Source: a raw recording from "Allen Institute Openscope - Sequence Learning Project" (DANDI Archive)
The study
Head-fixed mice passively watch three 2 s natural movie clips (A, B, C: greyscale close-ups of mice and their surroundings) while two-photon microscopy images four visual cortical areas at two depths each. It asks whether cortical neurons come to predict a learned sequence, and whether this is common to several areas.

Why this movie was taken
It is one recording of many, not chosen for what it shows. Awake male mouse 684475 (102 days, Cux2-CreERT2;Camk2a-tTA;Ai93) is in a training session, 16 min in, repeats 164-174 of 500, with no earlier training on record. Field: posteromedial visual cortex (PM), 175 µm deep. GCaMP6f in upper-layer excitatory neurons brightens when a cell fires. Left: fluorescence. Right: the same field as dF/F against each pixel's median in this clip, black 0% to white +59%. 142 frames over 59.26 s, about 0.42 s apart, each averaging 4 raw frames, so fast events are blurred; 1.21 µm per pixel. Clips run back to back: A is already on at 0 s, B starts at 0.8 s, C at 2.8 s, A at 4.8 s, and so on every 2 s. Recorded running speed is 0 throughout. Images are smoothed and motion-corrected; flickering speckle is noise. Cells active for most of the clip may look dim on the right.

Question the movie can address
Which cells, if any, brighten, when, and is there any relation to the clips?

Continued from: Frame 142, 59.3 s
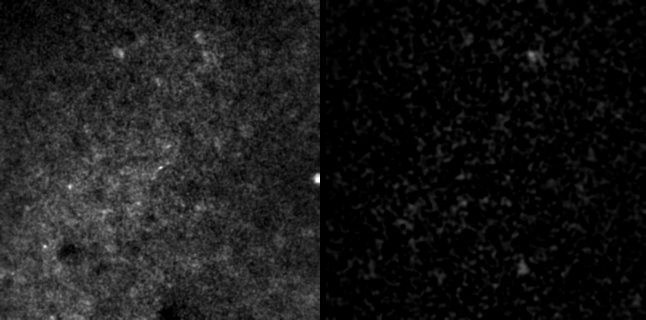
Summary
Layer 2/3 excitatory neurons in PM receive visual input and fire sparsely, and GCaMP6f reports that firing as delayed calcium rises. Small, changing groups of cells were active at recurring points of the six-second cycle. The C-to-A neuron usually rose late in C (3.8, 22.7, 28.2, 46.2, 52.1 s). A small soma then lit 0.1-0.6 s into A, beside the neuron that burst with calcium in its processes (5.9, 11.8, 47.9 s). Several mid- and lower-field somata followed at 0.5-1.0 s (5.5, 11.3, 17.7, 35.3, 47.5 s among others), and a ring-shaped soma by the small vessel peaked at 1.3-1.6 s (6.3, 12.2, 18.1, 30.3, 36.1, 42.4 s). Fine structures, dendrites or axons of one or more cells, lit 1.1-1.4 s into B, followed by a soma beside them and a corner source at B-to-C. Mid-C was often nearly silent (21.9 s). The edge neuron's burst began at 42.9 s, too soon after B's onset to be tied to it.

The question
Yes for several cells, over ten cycles. The fine structures lit in eight of ten B clips, and the soma beside them late in nine, one weakly. The corner source flared clearly at nine of ten B-to-C boundaries. The C-to-A neuron fired strongly at eight of ten boundaries, weakly at 58.8 s and not at 40.8 s. The small soma lit at eight of ten A onsets, and the ring-shaped soma clearly in seven of nine complete A clips. The large A burst came in only three of these nine. Activity in odd and even cycles matched in phase better than in any of 500 shuffles that shifted cycles independently. Fixed order in this clip cannot separate visual drive from anticipation. In the same field six days later, with clips and grey in random order (another recording), the C-to-A neuron fired late in C whether A, B, C or grey came next, and the fine structures and corner source still followed B. That favours responses to clip content, though the cells could have changed after training. Nothing here shows learning.

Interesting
1. The large A burst was rare while its small neighbour and the ring-shaped soma were regular, and cells failed in different cycles. One shared gate, such as arousal, does not easily explain this; cell-specific thresholds or inputs might. Confident in the variability, low confidence in the cause. Test: compare failures across all repeats with pupil size, face movement and eye position.

2. Calcium clearly filled the A-linked neuron's processes at 5.9 and 11.8 s, but little or not at all in other responses. Strong bursts may invade dendrites enough to engage plasticity; in mouse layer 2/3 cells, back-propagating spikes admit calcium in some branches but not their sisters (PMC8979587). Thin branches may simply fall below detection otherwise. Confident in the signal, unsure of its role. Test: faster multi-plane imaging of soma and dendrites, with dendritic calcium channels or NMDA receptors blocked.

3. The B-linked structures lit together in eight B clips but faded unevenly at 56.3 s. The repeated joint lighting favours branches of one neuron with different clearance over separate axons or cells sharing input. Moderate confidence, since depth shifts matter. Test: sparse labelling and volumetric tracing, then checking whether their events match trial by trial.

